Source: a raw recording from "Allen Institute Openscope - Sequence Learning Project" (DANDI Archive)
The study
Head-fixed mice on a running wheel passively watch three 2 s natural movie clips (A, B, C) while two-photon microscopy images four visual cortical areas. The project asks whether neurons come to predict a learned sequence, and whether this is common to several areas.

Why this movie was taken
It is one of many recordings, not chosen for what it shows. Clips and grey screen come in random order, with no earlier A-B-C training on record. Awake male mouse 686381, 118 days old, Cux2-CreERT2;Camk2a-tTA;Ai93: upper-layer excitatory neurons express GCaMP6f, brighter when a cell fires. Anteromedial visual cortex (AM), 169 µm deep, 27 min into the session. Left: fluorescence, fixed contrast. Right: dF/F against each pixel's clip median, 0 to +77%, so decreases are not shown. 142 frames, about 0.42 s apart, 0 to 59.32 s; 1.21 µm per pixel, each panel about 390 µm wide. Four raw frames averaged, motion-corrected, smoothed; brief events are blurred and flickering speckle is noise. Stimuli change every 2 s; grey starts at 12.8, 16.8, 22.9, 32.9, 44.9 and 56.9 s. Mean running speed per 3 s ranges from 1 to 24 cm/s, lowest at about 21-30 s.

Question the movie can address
Which cells, if any, change brightness, when, and is there any relation to the stimuli or running?

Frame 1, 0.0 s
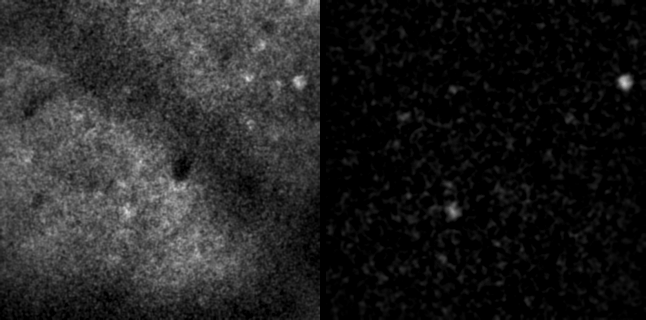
Layer 2/3 excitatory neurons in area AM carry GCaMP6f here. When one fires, calcium enters through voltage-gated channels and binds the sensor, which brightens within tens to hundreds of milliseconds and fades over roughly a second, so the signal is a smoothed trace of spiking. AM receives input from V1 and other areas, and in other work its neurons respond to moving scenes and are often modulated by running. With clips and grey in random order and no prior A-B-C training on record, this stretch can reveal visual or running-related responses, but not a learned prediction.

At the start the population is mostly quiet, as is typical of sparsely firing upper-layer cortex. One compact, soma-sized source is well above its own clip median and also stands out in raw fluorescence, so this is probably a neuron in or just after a burst; its onset precedes the clip. A second, weaker source is raised across the broad dark band, with perhaps a few fainter ones near noise. The diffuse glow is mainly neuropil, the dendrites and axons of many labelled cells. The band is probably the shadow of a surface vessel, and the small dark hole a vessel crossing the plane. One frame cannot link either cell to stimulus or running.

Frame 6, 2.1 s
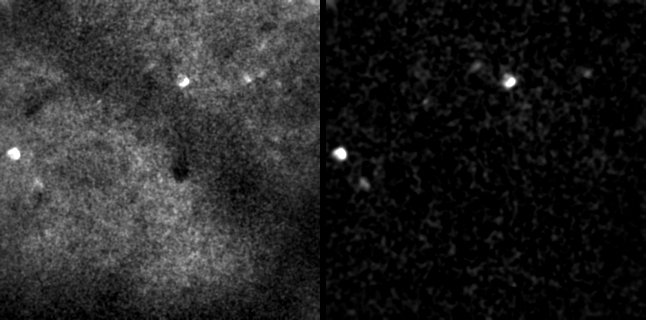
Activity passes from one small set of neurons to another, while most of the population stays quiet. The two cells active at the start hold or gain signal until about 0.8 s, so both probably kept spiking. They then fade, and neither stands out by 1.7 s, a decay consistent with calcium being cleared from the cytoplasm and unbinding from GCaMP6f. Two weaker soma-sized sources near them in brightness at 0.8 s are probably brief, smaller responses.

A neuron at the edge of the field, on the first dim cell's side of the vessel shadow, begins to brighten at 1.7 s. By 2.1 s it and a cell along the opposite border of the shadow reach the display ceiling, suggesting bursts of several spikes; their true peaks cannot be read.

Clip B began at 0.8 s, so these strong rises come about a second into it. They could reflect a feature within that clip, but running or spontaneous firing could explain them equally well, and one occurrence cannot decide.

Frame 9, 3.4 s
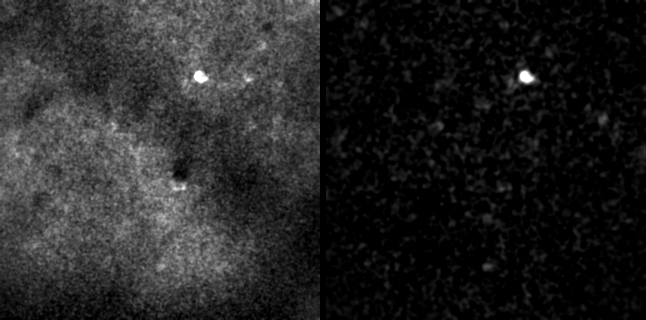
Firing passes to a third neuron as the earlier pair falls silent. The edge cell and the cell bordering the vessel shadow are still bright at 2.5 s, fade by 2.9 s and are near background by 3.4 s, as expected if spiking stopped and calcium was pumped out. While fading, the border cell forms a crescent, probably because GCaMP6f is largely excluded from the nucleus.

The new source is a separate neuron about 20 µm away. It is faint beside the fading cell at 2.9 s, then reaches the display ceiling by 3.4 s, so this is a handover between neighbours and not one cell moving. Adjacent cells in mouse visual cortex often have different preferences, although tuning is weakly clustered within tens of micrometres in V1 (PMC4974656), so proximity need not imply shared tuning.

A stimulus change falls near 2.8 s, making an onset response plausible, but averaging blurs the order and one coincidence cannot exclude running or spontaneous firing.

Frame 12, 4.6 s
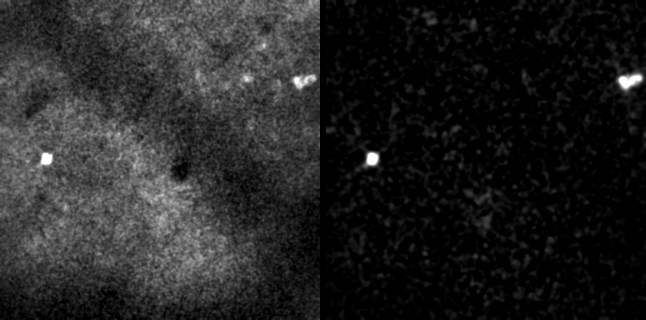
Activity briefly spreads to several neurons, then narrows to a new strong set. At 3.8 s, while the third neuron is still bright, at least four scattered cells show smaller rises, probably from one or a few spikes each. Three of them, and a further cell beside the vessel shadow that is strengthening, remain active at 4.2 s as the third neuron fades. All are near background by 4.6 s, so their firing was brief.

Meanwhile a cell across the shadow and a two-lobed source at the opposite edge, both faint at 4.2 s, reach the display ceiling by 4.6 s. The lobes are probably two touching neurons, though a soma plus its dendrite is possible. Their joint rise with a cell about 300 µm away suggests shared drive, or chance.

These rises come 1.4 to 1.8 s after the change near 2.8 s and before the next, near 4.8 s. That argues against a simple onset response and fits a later clip feature, but running and spontaneous firing remain possible.

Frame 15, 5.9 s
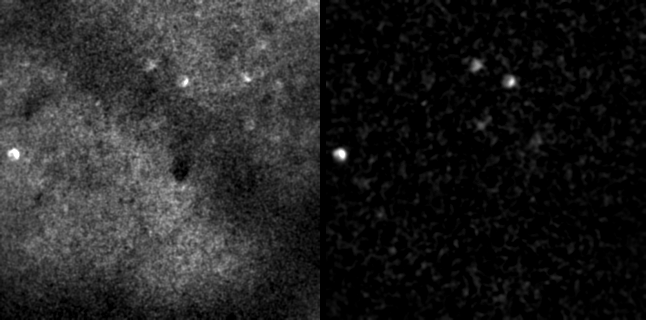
The strong firing of the late pair ends, and the two neurons that fired together at 2.1 s become active again. The cell across the shadow and the two-lobed source stay at the display ceiling at 5.0 s. Both have dropped to faint signals by 5.5 s and are near background by 5.9 s. This paired rise and fall strengthens the case for a shared drive, although the clipped peaks and GCaMP6f decay hide exactly when spiking stopped.

At 5.5 s the field-edge neuron, about 40 µm from the fading cell, brightens, and it is stronger at 5.9 s. The shadow-border neuron then rises at 5.9 s, with a weaker companion about 45 µm away. A diffuse patch that peaks weakly at 5.5 s may be an out-of-focus cell or neuropil.

The new rises follow the change near 4.8 s by roughly 0.7 and 1.1 s. The edge and border cells rose in the same order about 0.9 and 1.3 s after the change at 0.8 s, and the stimulus record lists clip B at both times. One repeat within the frame interval supports clip-locked drive by successive features, although running or chance cannot yet be excluded.

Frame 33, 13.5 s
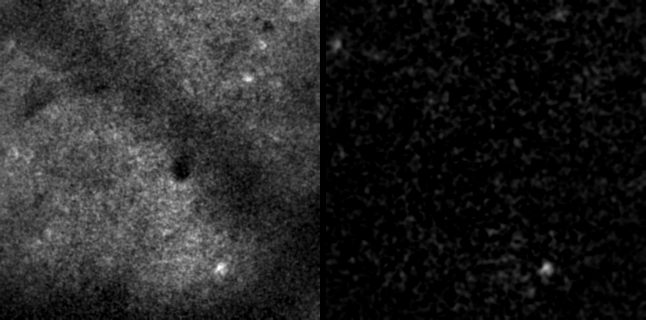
The population switches to another set for one clip, then repeats the edge-to-border order in the next two, and those cells fall silent soon after the screen turns grey. Clip A runs from 6.8 s: a neuron within the shadow and another about 115 µm away across it peak together at 7.6 s, then weaker cells follow at 8.0 to 8.8 s, including the rounder part of the two-lobed source. The field-edge and shadow-border neurons are quiet by then.

Clip B plays from 8.8 s and again from 10.8 s. The edge neuron is strong from 9.7 to 10.5 s, dims at 10.9 s and is strong again from 11.4 to 12.6 s. The border neuron is strong from 10.1 s and again from 12.2 s, each time after the edge cell, and a third cell on its side of the shadow joins both times. This order now accompanies all four showings of clip B, so visual drive is much likelier than spontaneous bursting.

At 13.5 s, 0.7 s into grey, the clip B cells have faded, as expected if drive ended. One soma is instead clearly active and a weaker one at the field edge is raised, so grey engages some cells. Running could still scale these responses.

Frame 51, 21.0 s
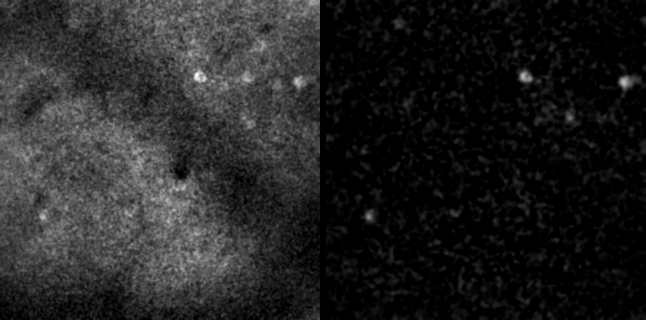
Clips and grey now clearly engage different neurons. The soma that stayed active in the last grey is dimmer at 14.7 s, undetectable at 16.0 s during clip B, and active again from 17.2 to 18.5 s in the next grey. Its weaker partner at the field edge returns with it, and a third cell across the shadow peaks at 17.7 s. All have faded by 19.8 s, so these cells probably respond to clip offset or are released from suppression by the clips. Two grey periods do not prove this, and spontaneous firing remains possible.

Clip B again drives the field-edge cell, near the ceiling at 16.0 s, then the shadow-border neuron, still bright 0.4 s into grey, so spiking or calcium decay carries over.

At 19.4 s, about 0.6 s into clip A, at least five scattered cells fire together, including the two that peaked together early in clip A at 7.6 s. They fade by 20.2 s as the rounder part of the two-lobed source and a few weaker cells brighten, also in the order seen before. At 21.0 s, as clip C begins, the neuron about 20 µm from the border cell starts to rise, as it did after 2.8 s. Each clip thus recruits its own recurring set.

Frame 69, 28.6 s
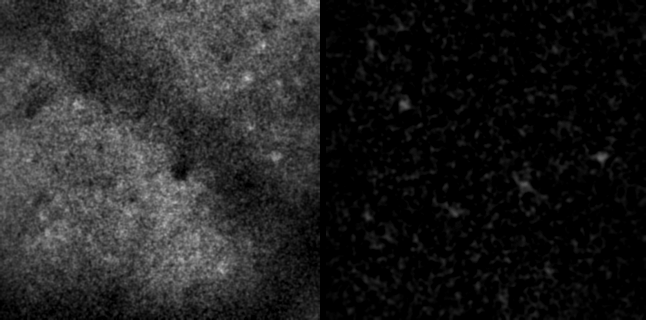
The population falls almost silent during the third grey screen, and the clips that follow evoke weaker versions of their usual responses. Late in clip C, the strong shadow-border neuron fades as another about 60 µm along that border fires at 22.3 s; the distant late pair then rises only partly at 22.7 s. Nothing stands out at 23.6 s, 0.7 s into grey. All three cells of the previous grey are absent, which weakens the clip-offset idea unless slow running suppressed them.

Clip C returns at 24.9 s. Its opening neuron reaches only about half its previous display level at 25.7 s, its partner is weak at 26.1 s, and the late pair barely appears. Clip A follows at 26.9 s, and its early cells are present but weak at 27.3 s. One cell toward the far edge stays faintly raised from 24.4 to 28.6 s, across a change, so it is not tied to a single clip.

The same clips thus recruit the same cells with less signal while running is slow, which fits lower arousal or response gain. Other work on AM found activity falling with running speed on average, unlike V1, but response reliability rising (PMC8967903), so this is not a simple running rule; this one slow epoch cannot separate running from other states.

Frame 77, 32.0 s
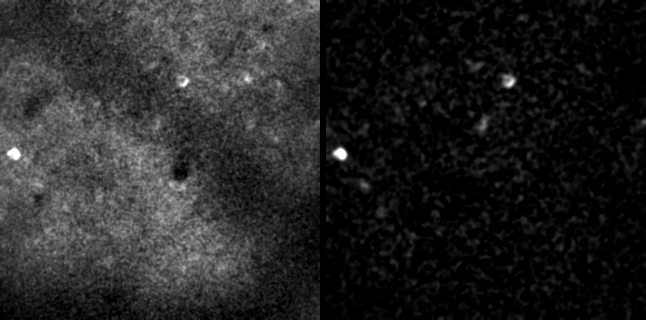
Activity recovers across two clips, first as moderate responses and then as a few strong ones. At 29.0 s, just after the change near 28.9 s, almost nothing fires. Clip A is now shown for a second time in a row, and its early pair, within and across the shadow, is active from 29.4 s, the latter lasting to 29.9 s. By 30.3 s a neuron near the far corner joins. It and two others persist to 30.7 s, probably each firing a few spikes, while a cell only faintly raised at 28.6 to 29.0 s fires more strongly.

These cells are dark by 31.6 s, 0.7 s into clip B, when the field-edge neuron is at the display ceiling. It stays there at 32.0 s as the neuron on the shadow's far border brightens, the usual clip B order. A weak diffuse source within the shadow spans both times.

Since clip A played at both 26.9 and 28.9 s, the stronger later responses in the second showing, above all after 30 s, cannot come from new clip content. Slow running ends at about 30 s, so rising arousal or running may have raised gain. The early pair had begun to respond before that in the 3 s averages, so running cannot be isolated.

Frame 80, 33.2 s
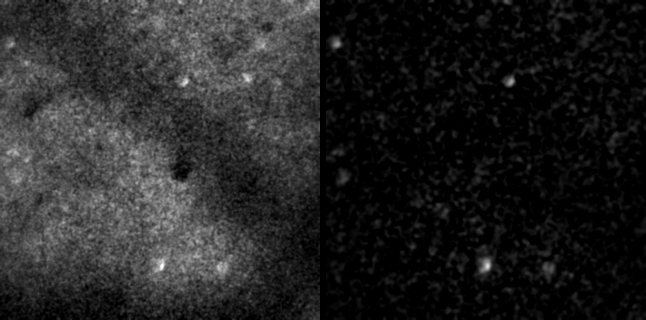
Neurons repeat the firing order of earlier clip B showings, confirming clip-locked drive after the slow-running period. The field-edge cell was already bright at 31.6 s, and the far-border cell followed at 32.0 s and reaches the display ceiling at 32.4 s, when a neighbour about 45 µm away joins it. These are the same positions, in the same order, as after the changes at 0.8, 4.8, 8.8, 10.8 and 14.8 s, and the first two rises come about 0.7 and 1.1 s into the clip, close to the earlier delays. Chance is now an unlikely explanation.

The edge cell fades at 32.8 s while another about 30 µm away peaks. At 33.2 s, 0.3 s into grey, the border cell is dim but still raised, probably from calcium decay. Three other neurons are now active. Two are the grey-responsive soma, just beginning to rise, and its field-edge partner, both absent in the previous grey. The strongest was faintly raised at 32.8 s, so averaging leaves unclear whether it began firing late in the clip or at offset.

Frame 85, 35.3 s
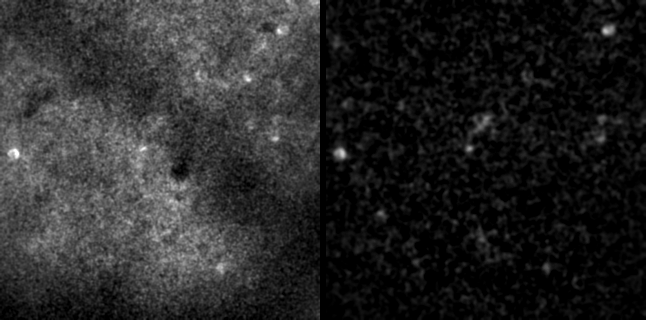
Grey now holds a small set of neurons active, and the active set changes as the clips probably resume near 34.9 s. The strongest cell at 33.2 s is nearly dark by 33.7 s, so it had probably stopped spiking around clip offset. A soma about 75 µm away, only weakly raised at 33.2 s, brightens by 33.7 s and stays bright to 34.5 s. That outlasts GCaMP6f decay from a single brief burst, so it probably kept firing. A field-edge neuron and a weaker source across the shadow are also raised for much of the grey.

The sustained soma dims at 34.9 s and is faint at 35.3 s, when the edge neuron is lost. If these are the pair from the first two greys, my offset or release-from-suppression idea regains support, and slow running could explain their absence in the third.

By 35.3 s two widely separated neurons are strongly active, one ring-shaped because its nucleus excludes the sensor. Weaker sources join them, consistent with early clip drive.

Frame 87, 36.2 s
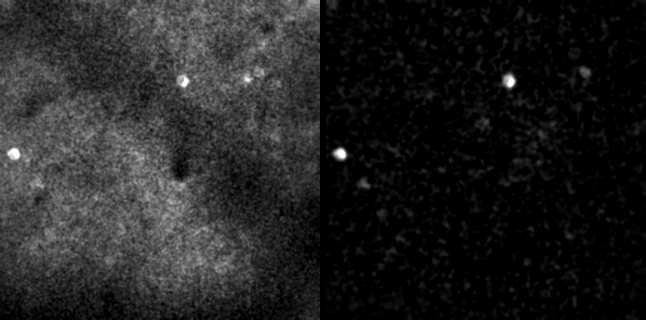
Clip B's usual pair fires again in order: strong firing narrows to one persistent neuron and then adds a second about 225 µm away, across the vessel shadow. The ring-shaped field-edge cell, already active at 35.3 s, reaches the display ceiling by 35.8 s and stays there at 36.2 s, so it probably kept spiking. The far-corner cell that was bright with it is almost lost by 35.8 s, consistent with a shorter burst followed by calcium clearance. The border cell across the shadow is barely raised at 35.8 s but at the ceiling by 36.2 s, which suggests a rapid burst.

Clip B began near 34.9 s, and these two cells become strong about 0.4 to 0.9 and 1.3 s into it, the edge cell first as in every earlier showing. Repetition makes visual drive by different features much likelier than spontaneous or running-related firing.

The diffuse source near the shadow weakens and two other faint ones appear. Vessel outlines also change, so a small focal shift may contribute to these weak signals, but it is unlikely to explain the strong rise.

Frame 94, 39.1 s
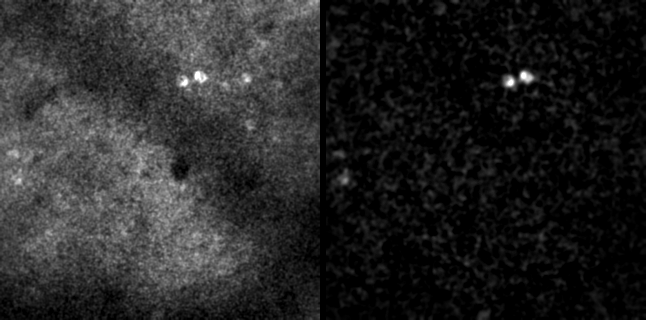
The population replays almost the same firing order about 2.1 s apart, the clearest sign so far of clip-locked visual drive. The field-edge cell, at the display ceiling at 36.2 s, falls to near background by 37.0 s, then is at the ceiling again at 37.9 and 38.3 s. Each time, the cell across the shadow is at the ceiling before it fades, and a neuron about 30 µm from it rises as it dims, at 36.6 and 38.7 s.

With changes inferred near 34.9 and 36.9 s, matching states recur at nearly equal delays, so probably the same clip played twice. A similar order at 31.6 to 32.8 s suggests a third showing. Running or spontaneous firing would less readily explain this timing. One faint source at 36.2 s returns more strongly at 38.3 s, so it was probably firing, not focal shift.

At 39.1 s, about 0.2 s after the next inferred change, a neuron about 20 µm from the dimming cross-shadow cell fires. It was absent at 37.0 s, hinting that a different clip has begun.

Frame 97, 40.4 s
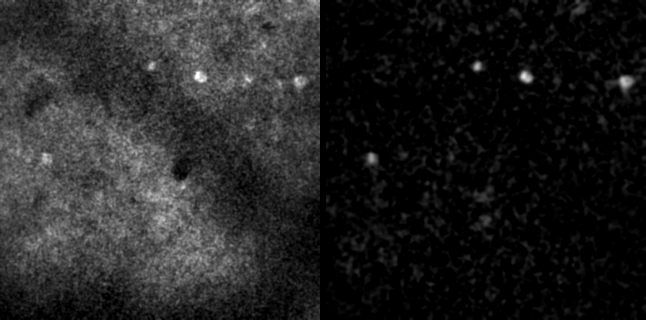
One neuron dominates as the older clip response decays. The cross-shadow cell is nearly gone by 39.5 s, so it had probably stopped spiking around the clip change. Its neighbour 20 µm away reaches the display ceiling at 39.5 s, stays there at 40.0 s and is dimmer by 40.4 s. That is long for one brief burst of GCaMP6f signal, so it probably fired for several hundred milliseconds.

This course, counted from the change inferred near 38.9 s, resembles the handover after the change near 2.8 s: early onset, a strong signal about 0.6 to 1.1 s in, then fading by about 1.5 s. Several scattered weak responses accompany it at 40.0 s, as they did at 3.8 s. If these are the same neurons, the earlier clip has probably returned, although positions only suggest this.

By 40.4 s a cell about 60 µm away along the shadow border strengthens, and two widely separated neurons join it, one on each side of the shadow. This fits later clip features recruiting another set, with running or spontaneous firing still possible.

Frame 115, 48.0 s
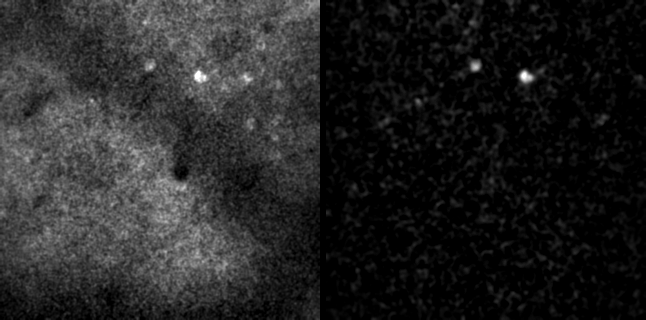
The population runs through clips C, A and C again, pauses in grey, and resumes with clip C. The shadow-border opener and its partner about 60 µm away, both raised at 40.4 s, are absent or faint at 41.7 and 42.9 s. They are strong at 44.2 s, gone 0.5 s into grey at 45.4 s, and active again at 48.0 s. These appearances come about 1.5, 1.3 and 1.1 s into three showings of clip C. The distant late pair follows at the clip's end, at 40.8 and 44.6 to 45.0 s, as after 2.8 s. In clip A between them, its early pair fires at 41.2 to 41.6 s.

The far-side edge neuron, the rounder part of the two-lobed source, fires at both ends of this stretch: with the late pair at 40.8 s, then most strongly alone at 42.1 to 42.9 s, late in clip A. It therefore responds in two clips, while its neighbour joins clearly only in clip C, which favours two neurons.

In grey, the same soma as in earlier greys is raised at 45.4 and 46.7 s and dark by 48.0 s, which supports an offset or release-from-suppression response. A second cell about 150 µm away across the shadow is also raised, but it outlasts grey to 47.1 s and was active in clips during slow running, so it is not specific to grey.

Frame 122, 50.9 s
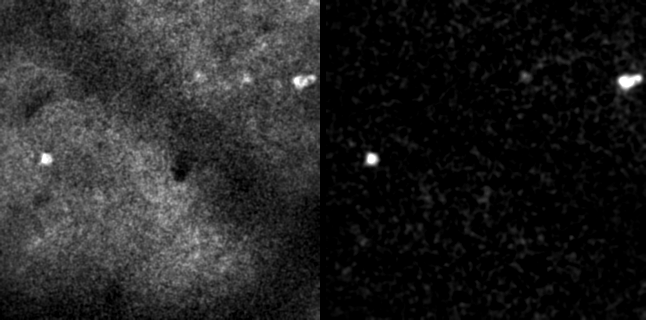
The population repeats a longer firing order, strengthening the case for one clip shown twice in a row. A neuron across the shadow and the two-lobed edge source, about 330 µm apart, appear together at 48.4 s, strengthen by 48.8 s and are dark by 49.6 s. They return at 50.5 s and reach the display ceiling by 50.9 s. If changes fell near 46.9 and 48.9 s, both rises come about 1.6 to 2.0 s into a clip, close to the delays of the same-looking pair at 4.2 to 4.6 s. Chance alone now explains this pairing poorly.

The strong shadow-border neuron fades by 48.8 s, fires hard again by 49.6 s, and decays as several scattered cells respond at 50.1 s, resembling the courses after 2.8 and 38.9 s. Different cells thus probably respond to successive features of one clip. Peak strength varies between showings, perhaps through running or arousal, and shared drive need not mean the distant cells are connected.

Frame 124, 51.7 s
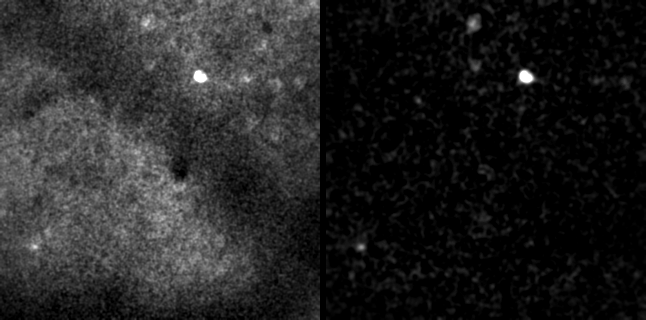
Firing passes from the distant pair to a single neuron on the shadow border as the next stimulus probably begins, near 50.9 s. The pair drops from the display ceiling to faint signals by 51.3 s and is near background by 51.7 s, so both cells probably stopped spiking together around the change. The border neuron, faint at 50.9 s, reaches the ceiling by 51.3 s and stays there at 51.7 s, suggesting continued spiking or a strong burst that has not yet decayed.

By position this is probably the neuron that was strong at 49.6 s, and its early rise also resembles those after 2.8 and 38.9 s, so the same clip may be starting again. After the pair ended near 5.0 s, by contrast, a field-edge cell fired next, so the pair's silence does not by itself trigger this neuron. A third showing predicts the pair's return near 52.5 to 52.9 s.

By 51.7 s a few weaker cells join, one across the shadow, probably with few spikes each.

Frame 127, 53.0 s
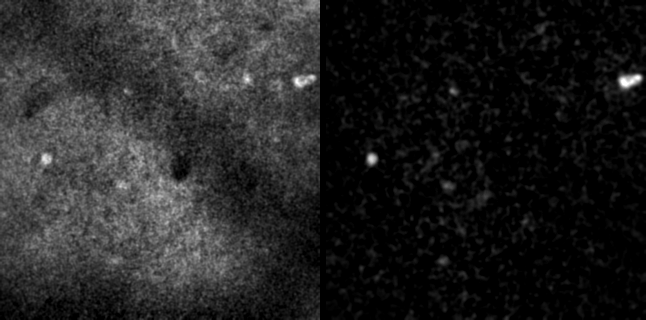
The population completes the predicted firing order, so the same clip has probably now played three times in a row. The shadow-border neuron fades at 52.2 s as its partner about 60 µm along the border fires, roughly 1.3 s after the change inferred near 50.9 s. Both weaken by 52.6 s, when the cross-shadow neuron and the distant two-lobed edge source become strong together. Their return falls within the forecast 52.5 to 52.9 s, about 2.1 s after the previous one. Visual drive explains this better than running or chance, though an internal rhythm near 2 s is not strictly excluded. My forecast came from repeated timing, so it is not evidence that the neurons themselves anticipate the clip.

By 53.0 s the cross-shadow cell is dimming while the edge source stays near the ceiling. They may share a visual trigger, but their firing or calcium clearance does not end in step here. Weak scattered responses remain too brief to interpret.

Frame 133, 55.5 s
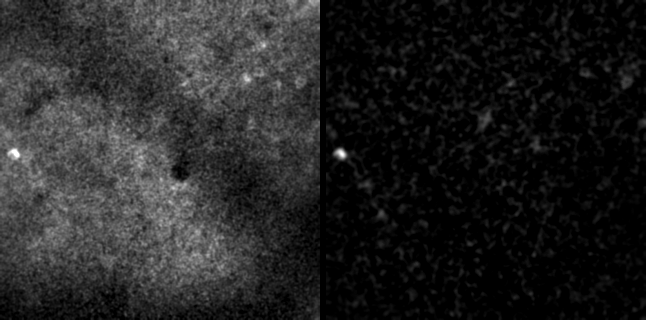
The clip C order breaks off and the population fires the clip A set instead. The distant pair collapses by 53.4 s. Two other neurons about 115 µm apart, one within the shadow, are bright then but gone by 54.3 s. They also fired together early in clip A after 6.8, 18.8 and 40.9 s, and more weakly in the two showings during slow running, so they mark this clip; clip A began near 52.9 s. The shadow-border neuron that opened each recent showing does not visibly dominate, which further weakens the idea of an internal 2 s rhythm. Both clip A cells were faintly raised at 53.0 s, but the change falls at that frame, so their exact latency is uncertain.

One lobe of the two-lobed source rises again alone from 53.9 to 55.1 s, as a round soma. It also fired alone late in earlier showings of clip A, at 8.4, 20.2 and 42.1 s. This strongly favours two touching neurons over one soma with its dendrite, one driven by both clips. Its signal outlasts a single brief burst, so it probably kept spiking, across the change near 54.9 s.

By 55.5 s, that neuron is faint and the field-edge cell is strongly active, about 0.6 s after the change. This resembles 5.5 and 31.6 s, as expected for clip B.

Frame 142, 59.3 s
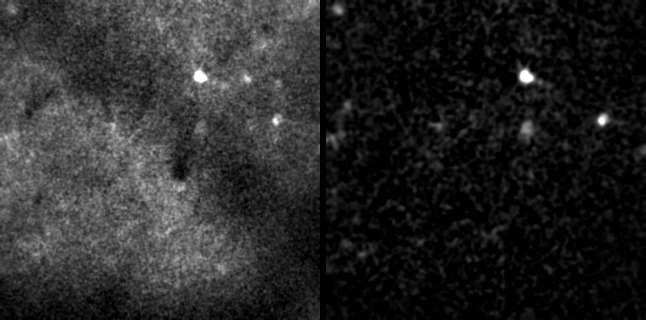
The population finishes the clip B sequence, hands over to the cells that fire in grey, and begins clip C. At 56.4 s the field-edge cell and the far-border cell are bright together. The edge cell dims by 56.8 s as its neighbour about 30 µm away rises, the order seen at 31.6 to 32.8 s and again after 35 s.

By 57.2 s, 0.3 s into grey, little but a weak far-border signal remains, consistent with spiking having stopped and calcium clearing. At 57.6 s three cells seen in earlier greys are raised together: the soma on the opposite side of the shadow from the border cell, the weak one at the field edge, and one on the border cell's side. The first stays weakly active to 58.9 s while the others fade. This return during faster running again supports a response to clip offset or release from suppression.

At 59.3 s, about 0.4 s after the change, the neuron about 20 µm from the far-border cell reaches the display ceiling. It opened each earlier showing of clip C. Another about 105 µm from it, on the same side of the shadow, is strong, which is unusual for this clip. The recording ends too soon to follow the rest, and this noisier frame makes the diffuse source uncertain. Overall, clip content best explains the recurring orders; running's contribution stays unresolved.

